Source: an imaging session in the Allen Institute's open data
# Visual cortex in a mouse that ignores one picture in eight

This mouse earned water by licking whenever a flashing picture was replaced by another. For seven of its eight pictures it was almost perfect, answering 227 of 234 changes within a second. When the eighth picture arrived it ran on, and licked once in 34 chances. Yet it licked readily when nothing had changed, provided that a flash had just been skipped.

Both errors would be expected of an animal that reacts to a surge of activity in rested neurons. Its primary visual cortex produces such a surge, which stands out most in the upper layers. The surge is weak for the ignored picture and partly returns after a skipped flash. It does not, however, predict the animal's single decisions. The same column of cortex holds two further surprises: a thin sheet rich in cells that report a picture's disappearance, and a hush that falls when the mouse halts during the task.

## The circuit and the experiment

Primary visual cortex receives signals from the eye through the thalamus. In the textbook account they arrive mainly in layer 4, pass up to layers 2 and 3, and leave from there and from layer 5. Responses weaken when a stimulus repeats, a process called adaptation. This gives the circuit a simple memory, because a new picture reaches cells and synapses that the old one has not tired.

The animal was a six-month-old female at a late stage of training in the Allen Institute's change-detection task. A natural picture appeared for 250 ms every 750 ms, with grey in between, for an hour. Only licks within 0.75 s of a change earned water, and about one answer in ten came too late. On 169 occasions a flash was omitted. Five minutes of grey screen came before and after the task. The mouse ran on a disc for 93% of the task, at a median of 43 cm/s.

Excitatory and inhibitory neurons alike carried the calcium indicator jGCaMP8s, concentrated in their cell bodies. Two-photon imaging followed 3,729 neurons in eight planes, each 400 µm wide, stacked from 48 to 321 µm deep. Activity is given as the percentage by which a cell's fluorescence exceeds its baseline. Each plane was sampled about ten times a second, but the samples fell at different moments in each flash, so averages resolve much finer timing. All measurements below come from this one session.

## 1. The cortex identifies the ignored picture but gives it a weak surge

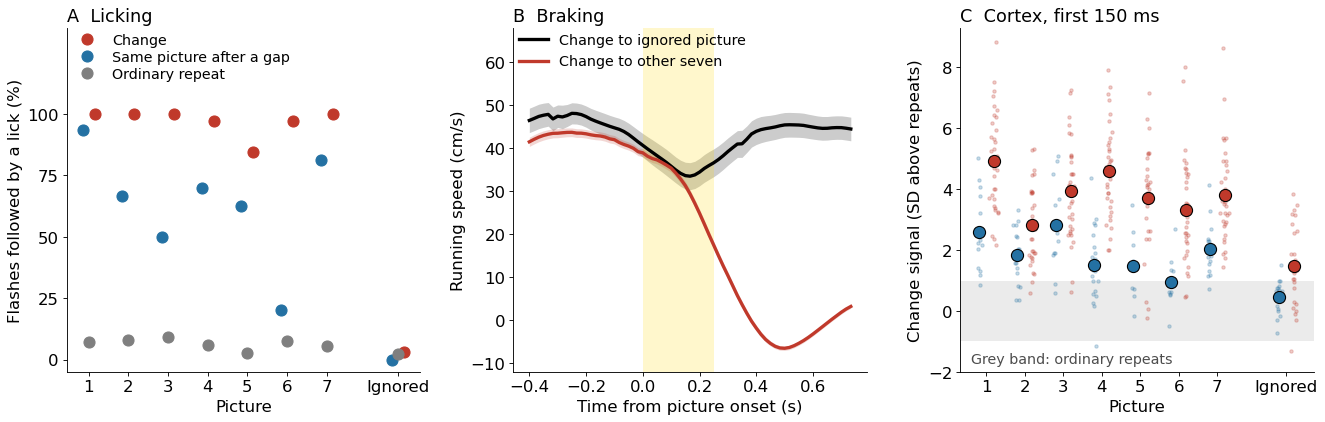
*Licking (A), running (B) and the early cortical change signal (C). In C, small dots are single flashes and large dots are means. Yellow marks a picture on the screen in all figures.*

The blind spot lasted all hour and worked in one direction only. The mouse answered all 35 changes away from the ignored picture. It slowed a little ahead of flashes in general. After a change to any of the other seven it braked from about 42 cm/s to a halt, and licked at a median of 0.52 s. After a change to the ignored picture it sped up again. The two speed profiles parted at about 180 ms, so activity in the first 150 ms precedes any clear difference in braking.

In that early window the neurons already told the pictures apart. Their pattern of activity identified the new picture on all 268 changes, including the 34 to the ignored one. It even distinguished the ignored picture's first appearance from its repeats, ranking them correctly about 98% of the time when the cells were weighted for that picture alone.

What was weak was the signal that changes have in common. This "change signal" is a weighted sum of the cells, with weights learned from pictures other than the one being tested. For the seven answered pictures it rose 2.8 to 4.9 standard deviations above ordinary repeats, with a mean of 3.9. For the ignored picture it rose 1.5. The difference held when running speed was matched and early repeats were left out. Only 78 cells clearly preferred that picture's first flash to its repeats, against 107 to 305 for the others.

Models built on synapses that weaken with use partly reproduce the lopsided errors that mice make in this task (PLoS Computational Biology, 2021, PMC8480767). A downstream circuit that watches for a general surge would likewise tend to miss this picture.

That cannot be the whole explanation. The 51 weakest surges for the other pictures averaged only 1.7, yet the mouse answered them as reliably as the strong ones. It answered none of the eight strongest surges for the ignored picture, all of them above 2. On a cruder measure, the plain rise in fluorescence over the whole flash, the ignored picture merely tied for last place. This patch of cortex sees only a small part of each picture, and with one ignored picture the match could be coincidence. Cause could also run the other way: a picture that is seldom answered is seldom rewarded, and learning may never have strengthened its response.

## 2. A skipped flash makes an old picture look half new

The mouse almost never licked at an omission itself, doing so on 2 of 101 occasions when it was not already licking. It licked at the next flash, which showed the same picture as before. For the seven answered pictures this happened on 66 of 99 occasions, against 7% of ordinary repeats. These licks came at 0.52 s, just as they did after real changes.

Lengthening the grey interval from 0.5 to 1.25 s brought the change signal back to 1.9, about half its size for a true change. The extra activity was specific to the picture. Across cells, it resembled the extra activity evoked by a change to the same picture (correlation 0.26) more than that for other pictures (0.06). This looks like recovery from adaptation in the cells that had been in use, more than like a general startle. The ignored picture recovered least, to below 1, and drew no licks in 18 chances.

Licking after omissions is known, and the same synaptic model predicts it. Here too the account fails on single trials. Among the seven answered pictures, the signal averaged 1.9 whether the mouse licked or held back.

## 3. A thin sheet of cells answers first and reports the picture's end

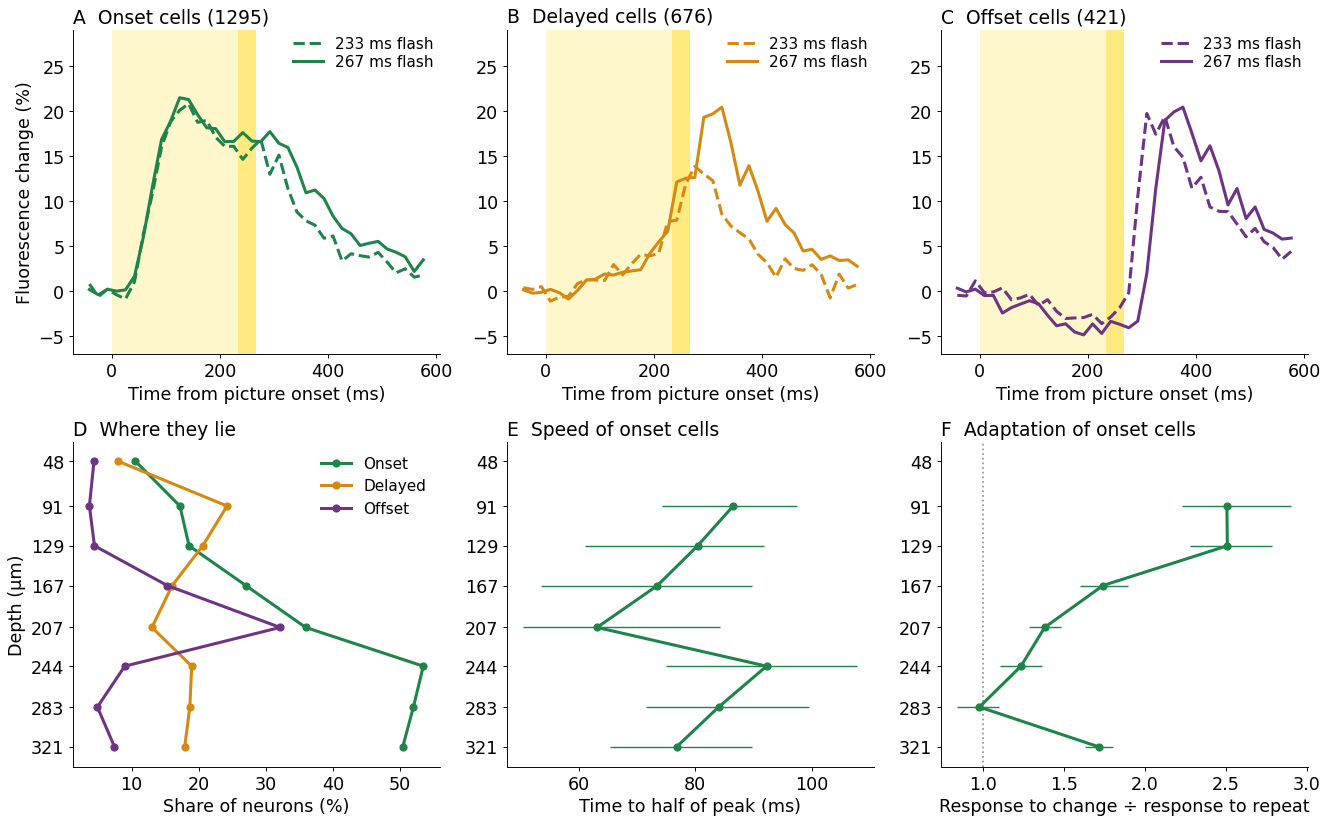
*Three groups of cells, chosen by their responses to repeats, answering their best picture (A–C), and how the column varies with depth (D–F). Bars show the middle half of the cells in E and 95% intervals in F.*

Three quarters of the neurons were reliably active at some point in the flash cycle of at least one picture. The share rose from about half at 91–129 µm to over 90% from 207 µm down. By the moment of their steepest rise, they divide into 1,295 onset cells, 676 delayed cells, 421 offset cells and 418 cells that rose later in the grey interval.

An accident of the display shows what drives them. Several hundred flashes lasted 233 or 267 ms instead of 250. Between the short and long flashes, the response of offset cells moved by 32 ms (95% interval 29 to 35), matching the 33 ms difference in duration. They reached half their peak about 55 ms after the picture vanished, whenever that happened. Onset cells did not move.

Offset cells were concentrated at one depth. They made up 32% of neurons at 207 µm and 15% at 167 µm, but only 4–9% in every other plane. Nine in ten offset responses survived stricter removal of light from the surrounding tissue. The 207 µm plane also had the fastest onset cells, which reached half their peak at a median of 63 ms. Just 37 µm deeper, onset cells took 92 ms, and at 91–129 µm they took 80–87 ms. The ranges overlapped widely, and cells at 167 and 321 µm were only 10–15 ms behind the leaders.

About half of the offset cells also had an onset response, but usually to a different picture. Only 6% responded to both the start and the end of their best offset picture. Their fluorescence sank while that picture was on, but sank as much when the flash was omitted, so the dip is the previous response fading. Stray light from the screen dropped during all eight pictures, so each ending was probably also a brightening. Most offset cells nevertheless answered the end of only one or two pictures.

Classical simple cells would behave this way, because removing a pattern of the wrong contrast excites them. Together with the short latency, this suggests that the sheet is driven directly by the thalamus. Its anatomical identity is a guess, since 207 µm is shallower than layer 4 is usually placed. Cell bodies do grow larger below it, from about 85 µm² in cross-section at 207–244 µm to 122 µm² at 321 µm. That would fit an approach to layer 5 in a thin or compressed cortex.

## 4. The upper layers favour change, and answer repeats late

Adaptation was uneven through the column. At 91–129 µm, onset cells responded 2.5 times as strongly to a change as to a repeat of the same picture. The ratio was 1.4 in the fast sheet, 1.2 at 244 µm, 1.0 at 283 µm and 1.7 in the deepest plane. Choosing cells by their response to repeats favours those that adapt least. With changes and repeats given equal weight in the choice, every depth adapted: the ratio was 2.7 at 91–129 µm, about 1.5 at 207–283 µm and 1.8 at 321 µm.

Averaged over all cells, a change added about two to three percentage points from 91 µm down. The upper cells stand out because repeats hardly drive their early response. The middle of the column thus gives a steadier report of the picture, while the upper cells stress that it is new. If the fast sheet is the input stage, the cortex itself sharpens this contrast. Weakening of the ascending synapses could do so, as could inhibition that builds with repetition, or simply a higher firing threshold.

During repeats, the commonest response in the upper planes was a late one. Delayed cells made up 44% of the responsive neurons there and reached half their peak at about 240 ms. They could be mistaken for offset cells, but they began to rise while the picture was still present. Longer flashes did not postpone that rise, but let it continue to a higher peak. The end of the picture cuts this response short.

The delayed wave follows the first by about 170 ms. Familiar stimuli are known to evoke oscillations near 5 Hz in mouse visual cortex (Journal of Neuroscience, 2021, PMC8018737), and this may be their second beat, a rebound from inhibition. A quarter-second flash is too brief to establish a rhythm.

## 5. One cell in ten ramps up when the pictures pause

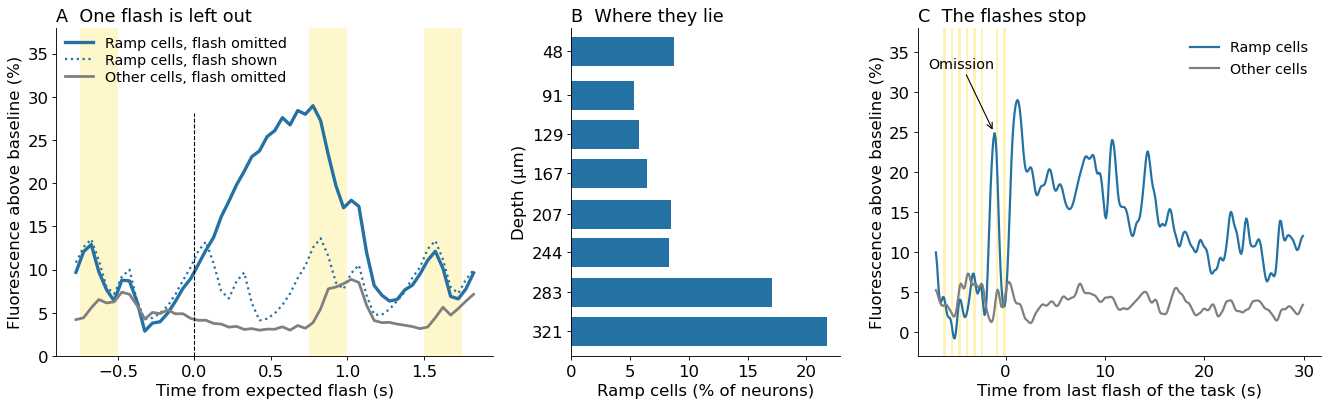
*Ramp cells during omissions (A, using cells chosen on separate trials), by depth (B), and at the end of the task (C).*

Average activity did not change during an omission, staying at 5.0% above baseline. Beneath that flat average, 360 neurons rose and 411 fell. No cell passed the same test for a rise at randomly chosen times. The rising cells climbed from about 4% to 28% above baseline, until the next picture cut them off. The size of the ramp had little relation to running speed and did not predict whether the mouse would then lick.

These cells do not seem to detect the omission. Their climb began about 0.3 s before the flash was due, as it did in every ordinary cycle, and passed smoothly through the expected moment. When the task ended they rose to 27% and then settled towards their grey-screen level of about 11%, though this is a single event and similar peaks later arose unprompted. The simplest reading is that pictures hold them down and that they overshoot when released. Electrical recordings in this task also found uninterrupted ramps (Science Advances, 2025, PMC12094227).

Such ramps are a known property of VIP inhibitory neurons, and are rare among upper-layer excitatory cells (eLife, 2020, PMC7043888). Here they occurred in 6% of neurons at 91–167 µm but in 19% at 283–321 µm. One in five is far more than VIP cells could plausibly supply, so many deep ramp cells are probably excitatory. Cell types were not identified in this recording.

The pause was not empty of information. About a second after the last picture had vanished, fluorescence still identified it on about 85% of omissions, and on about half after allowing for the slow decay of calcium. Chance was 12%. Rebounds specific to each picture would leave such a trace.

## 6. The column goes quiet when the mouse halts during the task

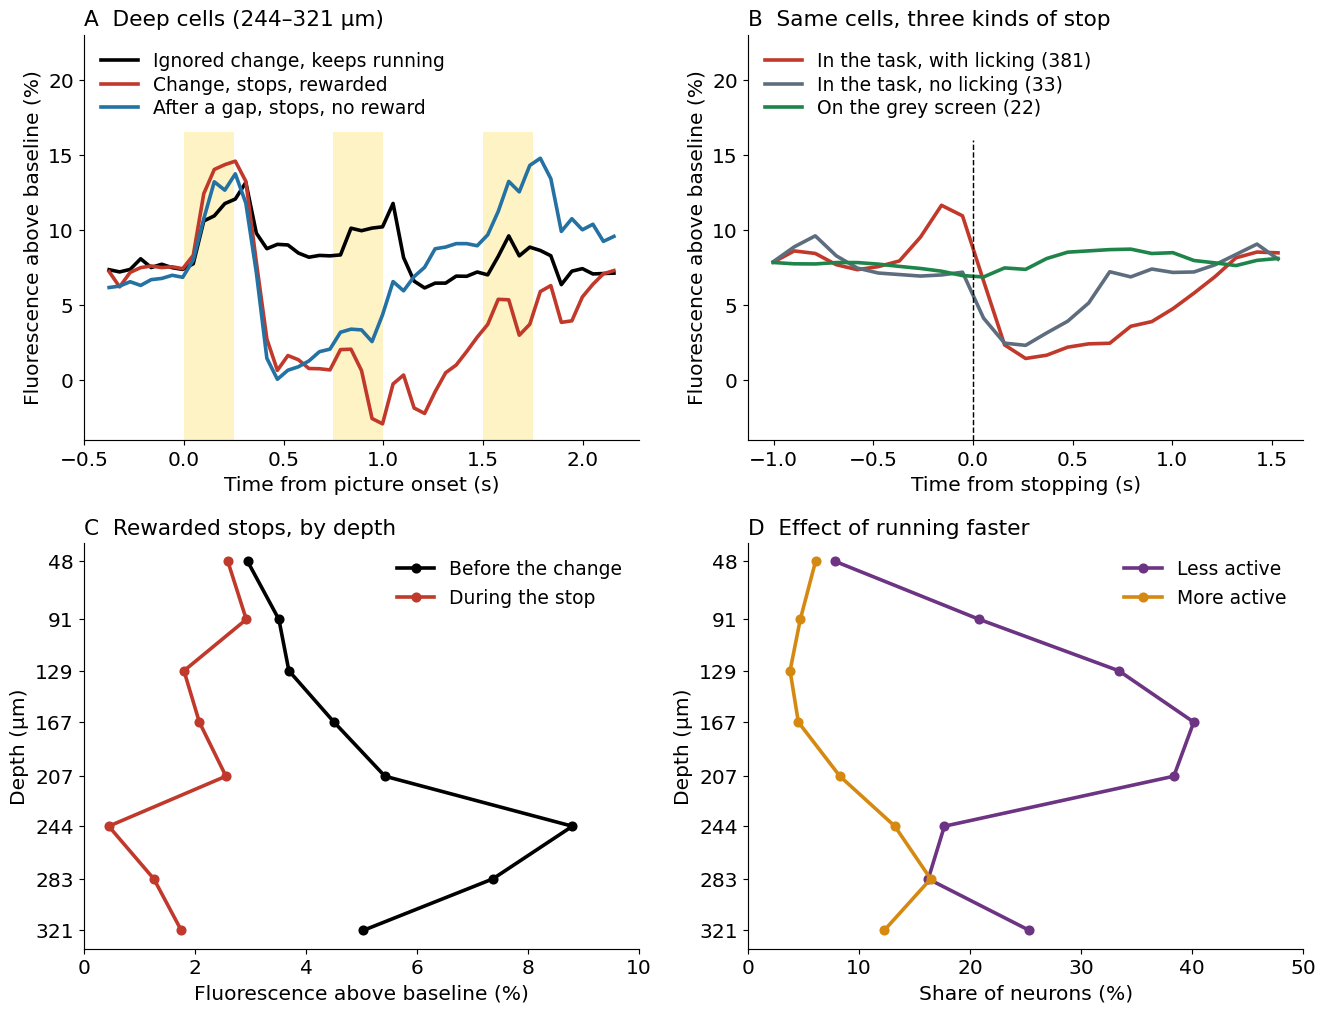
*Deep cells after a flash (A) and around three kinds of stop (B), and the fall at each depth (C). D shows the cells whose activity followed running speed on the grey screen.*

Within half a second of a rewarded change, activity at 244–321 µm collapsed from 7.5% above baseline to 1.2%. Of these deep neurons, 57% were clearly suppressed and 7% were excited. In the top three planes only 17% were suppressed, but cells there had less ongoing activity to lose. Calcium transients fell by about two thirds in both groups.

The mouse's errors help to separate the possible causes. A change was not enough: after the ignored picture, deep activity stayed at 8.5%. A change was not needed either, and neither was reward. Activity fell to 1.1% when the mouse stopped by mistake after an omission, and to 2.1% when it stopped and licked at an ordinary repeat. Even licking was unnecessary. In 33 task stops without a lick, activity fell by 5.3 percentage points, against 5.7 with licking, though it recovered sooner. Rewarded stops kept the cells quiet longest, through the next flash.

Stopping alone did not reproduce the effect. Across 22 spontaneous stops on the grey screen, deep activity showed no such fall. Those stops were gentler, but the hardest of them matched the gentlest task stops, which still lowered activity by five percentage points.

The suppression thus depends on both the halt and its setting. One guess is that a signal from motor or frontal cortex recruits inhibitory cells as the animal prepares to answer, and that stops without a lick are abandoned answers. Another is that stopping withdraws a boost to activity driven by the pictures. Movement of the brain is an unlikely sole cause, because deep cells with little ongoing activity barely dimmed. A blink or eye movement remains possible, since no eye measurements were available.

## 7. Faster running quiets more cells than it excites

Running is known to strengthen visual responses in mouse cortex, with effects that depend on cell type and context (eLife, 2016, PMC5030095). In this habitual runner, more cells went the other way. On the grey screen, 28% of neurons became less active as speed rose and 9% became more active, where chance would give 0.5% each. Without the slowest tenth of the time, the shares were 18% and 4%. During the task, with picture and repeat number accounted for, they were 32% and 15%. Individual cells tended to keep their preference between the two settings (correlation 0.54).

Depth mattered again. At 167 µm, suppressed cells outnumbered excited ones by 40% to 5%. At 244–283 µm the two groups were nearly equal, at 13–18% each. On the grey screen, cells at 91–207 µm averaged 5% above baseline when the mouse stood still and 3% at top speed. Inhibition that grows with speed could explain this. The mouse's brief pauses may also never have reached the restful state against which the familiar boost is measured. Arousal could not be separated from speed.

Horizontal position mattered much less than depth. Neighbours 15–30 µm apart in the same plane were barely alike in their picture preferences, with a correlation of 0.05 that fell to 0.01 beyond 300 µm. Their shared fluctuations from flash to flash fell from 0.04 to 0.02. About half of even this likeness may be shared background light. In this column, cells that prefer different pictures are intermingled, while depth shapes when a cell responds, how strongly it adapts and how it follows the animal's actions.

